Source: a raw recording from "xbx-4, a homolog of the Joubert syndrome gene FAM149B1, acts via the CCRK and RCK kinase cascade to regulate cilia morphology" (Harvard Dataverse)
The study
The authors filmed GFP-tagged XBX-4 in sensory cilia of live worms, wild type or mutant for dyf-18 (which encodes the CCRK kinase), and used recordings to make kymographs and measure particle velocities. All deposited recordings are included, also those filed as not moving or discarded, so movement should not be assumed.

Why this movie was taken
It is one of the wild-type recordings of the AWA olfactory neuron, in the head. Grey is XBX-4::GFP, expressed from a gpa-4-derived AWA promoter (promoter and tag order inferred from the file name); dendrites and tissue autofluorescence may also appear. One panel, single focal plane, one channel (488 nm); 512 x 512 px, 0.133 µm per pixel; 273 frames, 0.262 s apart, 0 to 71.4 s. Each frame averages three raw frames taken 87.5 ms apart, which can blur fast motion. Contrast is fixed (gamma 0.5), bright spots may clip, and bleaching is not corrected. The stack was probably motion-aligned: shifting black edges, whole-image jumps or rotations can be artefacts. No stimulus is recorded; age, immobilisation and orientation are unknown.

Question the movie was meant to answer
Where is XBX-4::GFP in wild-type AWA cilia, and does any of it move along them?

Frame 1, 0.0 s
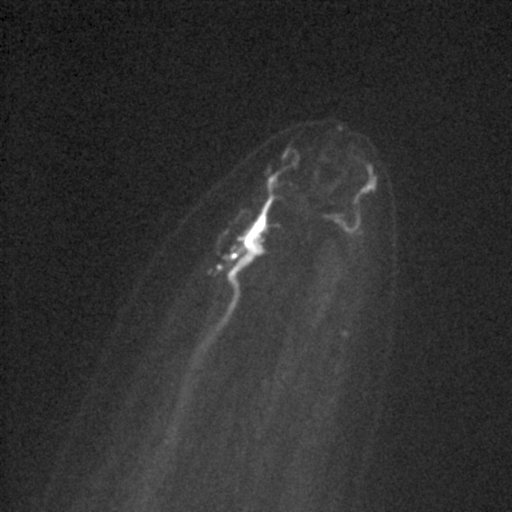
The AWA olfactory neurons, one on each side of the head, each send a dendrite toward the nose, ending in a branched, filamentous cilium wrapped by the amphid sheath glia. In other work, these cilia carry odorant receptors such as ODR-10, which detects diacetyl. Intraflagellar transport (IFT) builds and maintains cilia: kinesin-2 motors carry cargo outward and dynein returns it. CCRK-family kinases such as DYF-18 help regulate IFT and cilium length, and mammalian FAM149B1 has been linked to CCRK. The experiment asks whether XBX-4 enters wild-type AWA cilia and travels along them like IFT cargo.

XBX-4::GFP is already in the neuron's distal end, most abundantly in a swelling where the dendrite arrives after a sharp bend. This is probably the ciliary base and proximal cilium, though overexpression could exaggerate the pool and clipping hides its detail. Weaker XBX-4 extends into a tapering process that ends in a thin loop near the nose, and into short side projections that fit AWA branches. A folded, dimmer process on the opposite side is probably the partner AWA cilium, partly in focus. The puncta beside the swelling may be shed vesicles, glial material or branches seen end-on. One frame shows XBX-4's distribution but cannot establish transport.

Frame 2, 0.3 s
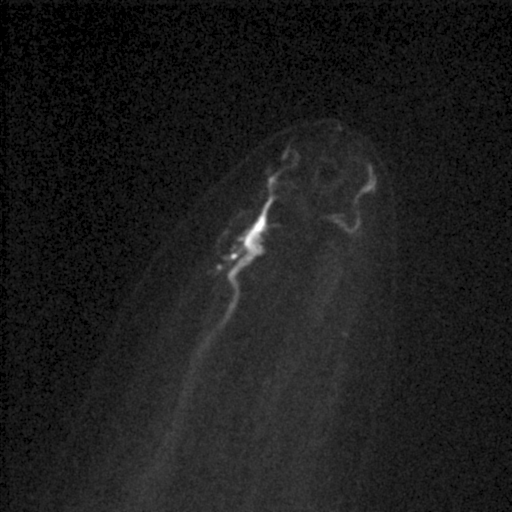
XBX-4 has not visibly redistributed in this quarter second. The AWA dendrite, swelling, distal loop, side branches, neighbouring puncta and partner cilium all keep their shapes and positions. The neuron, the surrounding tissue and the empty background all dim together, so this is a change in illumination or detection, perhaps with some early bleaching, rather than XBX-4 leaving the cilium.

With less clipping, the swelling shows an uneven XBX-4 pool. The protein is densest in an elongated core that continues into the tapering process, while a paler lobe with short, finger-like edges lies on the side facing the dendrite. XBX-4 is therefore probably concentrated around the proximal cilium, with the lobe being either the dendritic ending or overlapping branches.

Stillness here says little about transport: in other worm cilia, IFT runs at roughly 0.5 to 1.3 µm/s, so a particle would have moved only about 0.1 to 0.3 µm.

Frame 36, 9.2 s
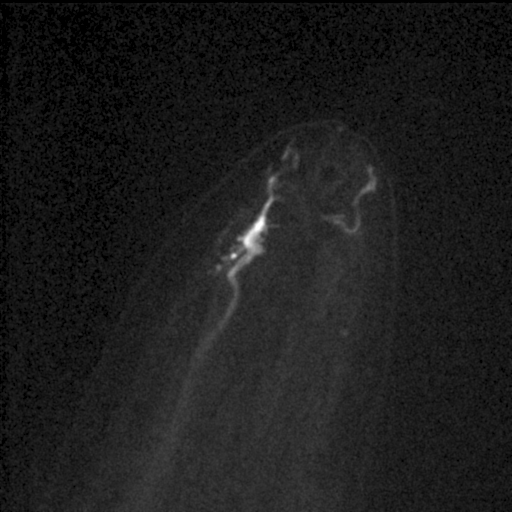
AWA keeps the same arrangement of XBX-4 over these nine seconds, although its fluorescence is slowly falling. The tapering process loses about a tenth of its signal and the partner cilium slightly less, which fits bleaching. The dendrite and the paler lobe lose about 15 to 20%. That could mean focus drifting off the dendritic side, or real XBX-4 loss there, and the movie cannot yet tell which. No build-up appears at the tip. The core is too close to clipping for its level to be trusted.

The brightest punctum beside the swelling stays in place, so it is not behaving like a moving IFT particle; a fixed branch, varicosity or deposited vesicle fits better. At typical worm IFT speeds a particle could travel about 5 to 12 µm in this time, but no directed movement stands out along the tapering process yet.

Toward the nose, the distal loop reads as a loop in some moments and as separate short strands in others, and a thin, straight filament runs on from it nearly to the head's edge. The head itself has not shifted measurably, so small focus changes and weak signal explain the flicker better than branch remodelling.

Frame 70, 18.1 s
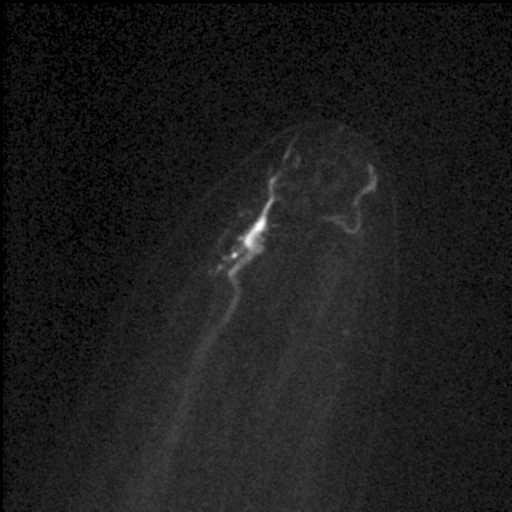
XBX-4 now shows signs of directed movement in AWA. Along the tapering process, which is probably the ciliary stalk, faint crests and gaps in XBX-4 slide outward at roughly 0.5 to 0.8 µm/s, most clearly from about 12 s. They amount to only about a tenth of the local signal, so they are easily missed against the standing pool. Their speed fits kinesin-2-driven IFT, and in other work the IFT protein OSM-6 moves in the AWA primary stalk but very rarely in its thin branches (PMC11593760). The main pool at the probable ciliary base and proximal cilium stays where it was.

Toward the nose, XBX-4 still marks a thin, straight filament about 3 to 4 µm long, reaching almost to the head's edge beside the looped strand. It has been present at similar strength since the start, so it is a stable distal branch rather than new growth. XBX-4 thus probably reaches far into the AWA arbor. The arc beside the swelling also persists and ends in a small curl, which fits a thin branch or membrane fold.

The dendrite and the paler lobe have now lost about a third of their signal, against about a tenth in the tapering process, through defocus, bleaching or real depletion. The brightest punctum stays beside the swelling, and the partner process keeps its folds.

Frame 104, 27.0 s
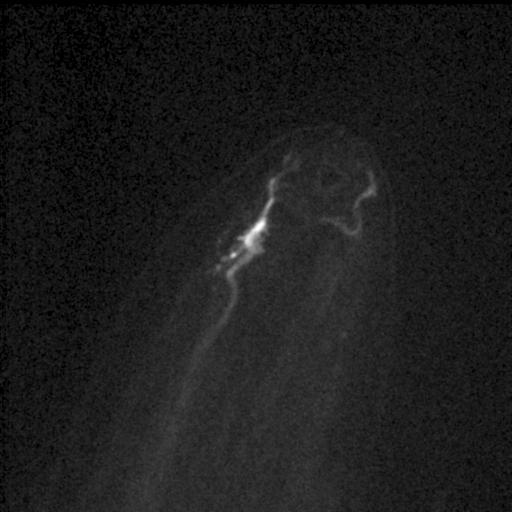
The head starts to move, and AWA's finest endings leave view together. From about 24 to 25 s the nose, the partner cilium and the dendritic bend begin to swing about the swelling, by about 1° in the image plane so far. The swelling seems fixed probably because the recording was aligned on it.

As the swing starts, the straight filament that reached toward the nose fades within a few seconds and leaves short, faint strands beyond the tapering process. On the other side, the partner cilium's arm pointing toward the nose begins to fade too, although its hairpin fold remains. Simultaneous loss on both sides fits endings leaving the focal plane through tilt, and needs neither retraction nor XBX-4 removal. Muscle activity or passive slippage could cause the movement; neither is visible.

The dense core, tapering process and brightest punctum persist. Along the tapering process, faint XBX-4 crests still slide outward, one around 20 to 23 s at close to 0.8 µm/s, which supports anterograde IFT-like traffic through a mostly standing pool. No matching inward movement is resolved.

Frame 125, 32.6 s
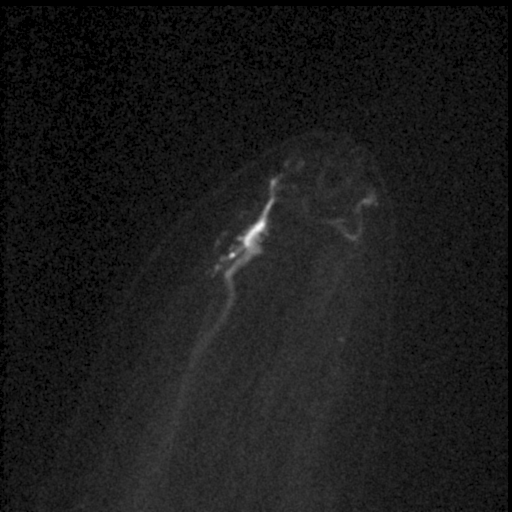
The head keeps swinging and carries both AWA endings with it. Nose, partner cilium and dendritic bend turn together about the brighter swelling, from about 1° to nearly 3°, which moves the partner's hairpin by roughly 0.8 µm from its starting place. The main XBX-4 pool looks stationary probably because the recording is aligned on it, so this does not show that it is better anchored.

The partner's arm pointing toward the nose, roughly 3 µm long and already fading at 27.0 s, is almost gone by about 30 s, leaving a compact knot above the persistent hairpin fold. It disappears over the same few seconds as the AWA filament on the other side, so both have more likely tilted out of focus than retracted; real shortening that fast would be far outside usual ciliary dynamics. Head-muscle or pharyngeal activity could cause the movement, though neither is visible here.

Along the tapering process, XBX-4 gives its clearest sign of transport. From about 29 s a gap followed by brighter crests slides outward over several micrometres at about 0.7 to 0.8 µm/s. Head motion is much slower and does not follow that path, so outward IFT-like traffic is the better explanation. The dense core, brightest punctum and arc persist.

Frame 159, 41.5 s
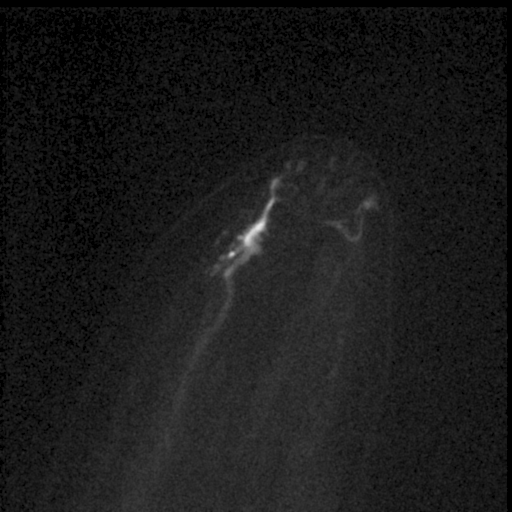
AWA keeps its XBX-4 distribution while the head's swing slows, from nearly 3° to a little under 4° from its starting pose. The dense core and tapering process persist without a visible build-up at the tip, and the brightest punctum stays beside the swelling. The arc next to it strengthens slightly around 33 to 34 s and otherwise stays faint but present, which fits a fixed branch rather than repeated growth and loss. The loop toward the nose now shows as two short strands, probably another view of the same branch.

XBX-4 crests still slide outward along the tapering process at about 0.7 µm/s, with no comparable inward movement. Continued outward supply without tip build-up suggests that XBX-4 returns in smaller or more dispersed amounts, by diffusion or by retrograde IFT too faint to see, although a modest build-up could be hidden by bleaching.

The dendrite and the paler lobe are now at about half their early signal, against about 80% in the tapering process and node, so focus has probably drifted off the dendritic side, unless XBX-4 there is truly falling. The partner cilium keeps its hairpin and blurred knot. Its short arm has not reappeared, so the head has not returned to its earlier pose, but I cannot confirm that the arm's loss was only tilt.

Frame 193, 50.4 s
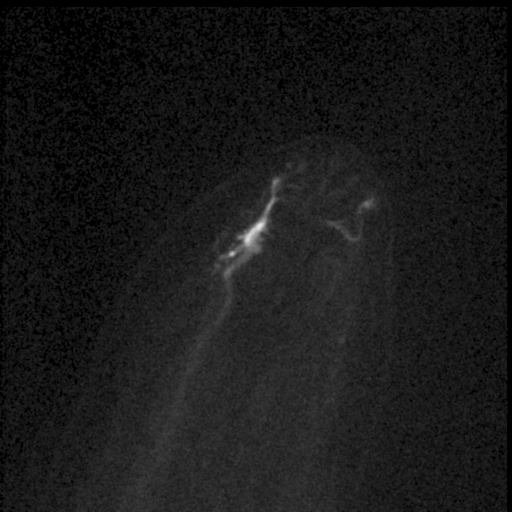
AWA still holds its XBX-4 pool in the same place, but its view is dimming as focus drifts. Between about 42 and 50 s the core and dendrite lose about a tenth and the paler lobe about a sixth, and the partner's knot and the autofluorescent tissue dim too. Dimming of unlabelled tissue points to focus or bleaching rather than XBX-4 leaving the neuron. The strands toward the nose and the nose outline are also fainter, while the arc beside the swelling remains faint but present.

The partner's hairpin, rounded at 41.5 s, is now slightly more angular, and its knot is more compact. This probably reflects passive bending or tilt as the head completes its slow swing, and its short arm has not clearly returned.

XBX-4 crests continue to move outward along the tapering process at about 0.7 µm/s. From the dendritic bend to the bright distal end is about 14 µm, which that speed would cover in about 20 s, so there has been time for more than one crossing. No obvious tip build-up appears. Outward traffic is therefore probably balanced by a return that is too faint or too diffuse to see here.

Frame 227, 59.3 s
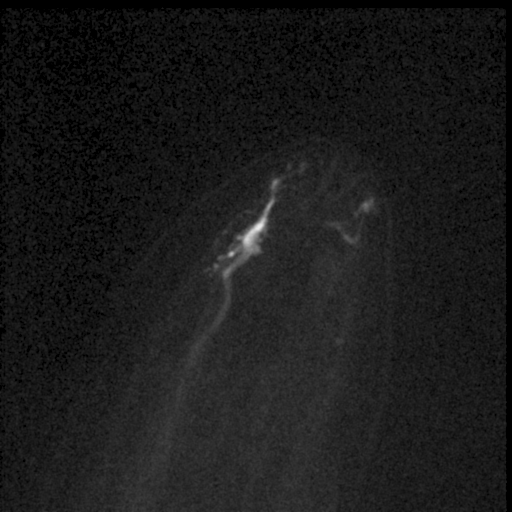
AWA's view changes abruptly at about 51 s, when the focal plane appears to jump within a quarter second. The dendrite and the paler lobe brighten by about 30 to 40% and the core and tapering process by about 10%, while the brightest punctum dims by nearly 20%. Opposite changes in neighbouring structures cannot come from illumination, and nothing travels between them, so this is a shift in depth rather than XBX-4 moving. It also shows that at least part of the earlier fading on the dendritic side was loss of focus. The strands toward the nose become distinct again at the same moment, joined to the tapering process by a thin link, which fits pre-existing branches.

Beside the swelling, the row of XBX-4 spots, present since the start, brightens with the dendrite and again extends about 4 µm, continuing away from the brightest punctum. Its alignment makes varicosities or crossings of a thin, undulating branch somewhat likelier than scattered shed vesicles, though vesicles or glial material remain possible; in other work AWA exports vesicles to the sheath glia (PMC8492061). The fainter spots cannot be matched reliably between views.

The partner cilium keeps its angular hairpin, while the limb leading to its knot is fainter. The jump makes movement along the tapering process hard to judge in this interval.

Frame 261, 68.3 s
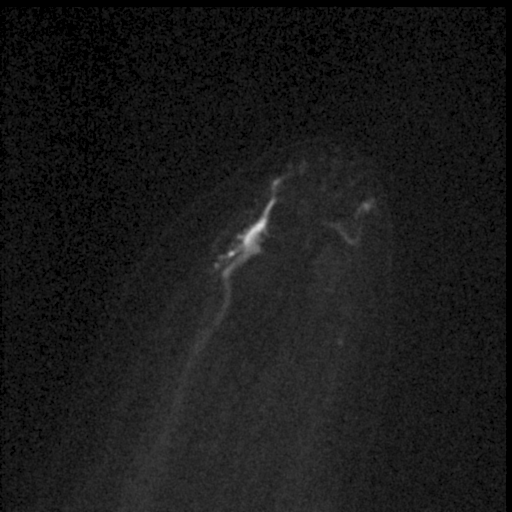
AWA still keeps its main XBX-4 pool at the probable ciliary base and proximal cilium. The dense core, paler lobe, tapering process and brightest punctum all stay put. Toward the nose, a thin, faint strand about 2 µm long still joins the small bright end of the tapering process to the separate strands beyond, as it did in the opening seconds. Those strands are therefore distal parts of the same arbor, seen as fragments when focus changes, rather than detached material.

Along the tapering process, a pair of faint XBX-4 crests slides outward at around 59 to 62 s. The outward bias is weaker than before, as expected if bleaching and background now hide much of the traffic.

The row of spots beside the swelling keeps its position and overall brightness, with only its outermost, faintest members coming and going, so nothing there is travelling inward. The arc next to it is at its dimmest, which focus and bleaching can explain. The partner's hairpin stays angular, now with two thin, nearly parallel strands between it and the knot, so the folded cilium probably has more than one filament there.

Near the end of the recording, XBX-4 clearly occupies the AWA distal ending and probably its cilium, as a standing pool with a small outward-moving part.

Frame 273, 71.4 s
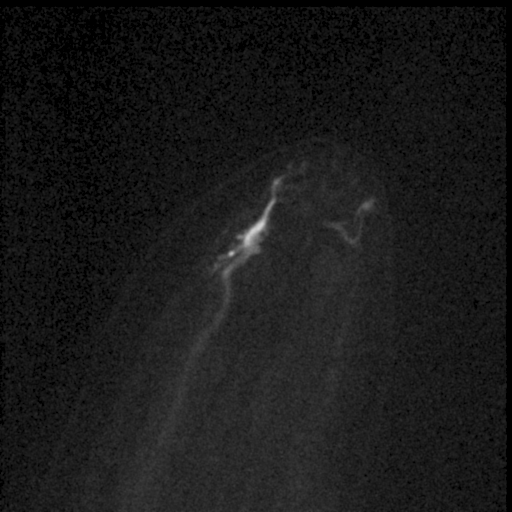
AWA ends the recording with its XBX-4 pool still concentrated at the probable ciliary base and proximal cilium. The dense core, tapering process and brightest punctum hold their places, and the strand toward the nose still runs on from the bright end of the tapering process.

The partner cilium keeps its angular hairpin. XBX-4 marks the thin limb joining the hairpin to the knot, about 5 µm long, which flickers near the detection limit in these three seconds but never moves. A continuous process with weak signal and slight focus changes explains this better than XBX-4 delivery. A faint dot farther back on the partner's side also persists in place; it has only been carried with the head, so it is not evidence of transport.

The tapering process, its distal node and the brightest punctum retain about two thirds of their early signal, while the dendrite and the paler lobe retain less than half. Bleaching and focus account for at least part of this, and real XBX-4 loss from the dendritic side cannot be excluded. Over 71 s, XBX-4 occupies the AWA endings as a lasting pool through which a small fraction moved outward in the tapering process. Return movement was not resolved.

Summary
The AWA olfactory neurons send dendrites to the nose, where each ends in a branched sensory cilium. In other work, kinesin-2 and dynein maintain cilia by IFT, CCRK-family kinases such as DYF-18 regulate it, and XBX-4 acts through DYF-18 (PMC9391949). From 0 to 71.4 s, XBX-4 stayed concentrated in a swelling beyond the dendritic bend, probably the ciliary base and proximal cilium, with weaker signal in the dendrite, tapering process and finer branches. Along the tapering process a small part of it moved outward at about 0.7 to 0.8 µm/s, most clearly between about 12 and 50 s. No tip build-up was evident.

A straight filament reached toward the nose from the first seconds. It faded between about 24 and 29 s, together with the partner cilium's noseward arm (about 26 to 30 s), just as the head began a slow swing that reached nearly 5° in the image plane. At about 51 s the focal plane apparently jumped: dendrite and paler lobe brightened while the brightest punctum dimmed. Tilt and focus explain these changes better than growth, retraction or bulk XBX-4 delivery. The preparation dimmed at once after the first frame and then bleached slowly, so absolute XBX-4 levels cannot be followed.

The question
The movie answers location fairly well: XBX-4 occupies the distal endings of both probable AWA neurons, with its main pool at the probable ciliary base and proximal cilium (0.0, 18.1 and 71.4 s). Weaker XBX-4 reaches distal branches (0.3 to 23 s, and 51 to 71.4 s). Without a transition-zone or membrane marker, the ciliary boundary is inferred.

It also gives moderate evidence for movement. At the full frame rate, faint XBX-4 crests and gaps, about a tenth of the local signal, slide outward along the tapering process, clearest near 12 to 15, 20 to 23 and 29 to 35 s. The outward bias is absent from strips of tissue on either side. One of two other wild-type recordings examined showed a weaker bias of the same kind. The speed fits anterograde IFT, which in other work is seen in the AWA stalk and very rarely in its thin branches (PMC11593760). These are bands rather than cleanly resolved particles, so the speed is approximate. No inward movement was resolved, and faint retrograde traffic would have been missed. The brightest punctum stayed beside the swelling throughout, and no transport was resolved in the fine branches or the partner cilium.

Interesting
1. XBX-4 marks a row of spots beside the swelling from start to end. These could be varicosities on a thin branch, or vesicles passed to the sheath glia. I favour a branch, with low to moderate confidence. Membrane and glial markers, volume imaging and electron microscopy could distinguish them.

2. XBX-4 persists in a small bright node at the far end of the tapering process, about 7 µm beyond the swelling's core, where finer strands begin. It could be a branch point, a site where XBX-4 leaves IFT trains, or simply thicker or folded membrane. The node is clear, but its meaning is uncertain. Compare XBX-4 with a membrane marker and an IFT protein, and bleach the node to measure exchange.

3. XBX-4 moved outward without a visible return or tip build-up. It may ride anterograde IFT and then come back by diffusion or in retrograde trains too dim to see, with low to moderate confidence. Bleaching the tapering process before filming, dual imaging with an IFT protein, and the same measurement in kinesin-2 and dyf-18 mutants would test this.

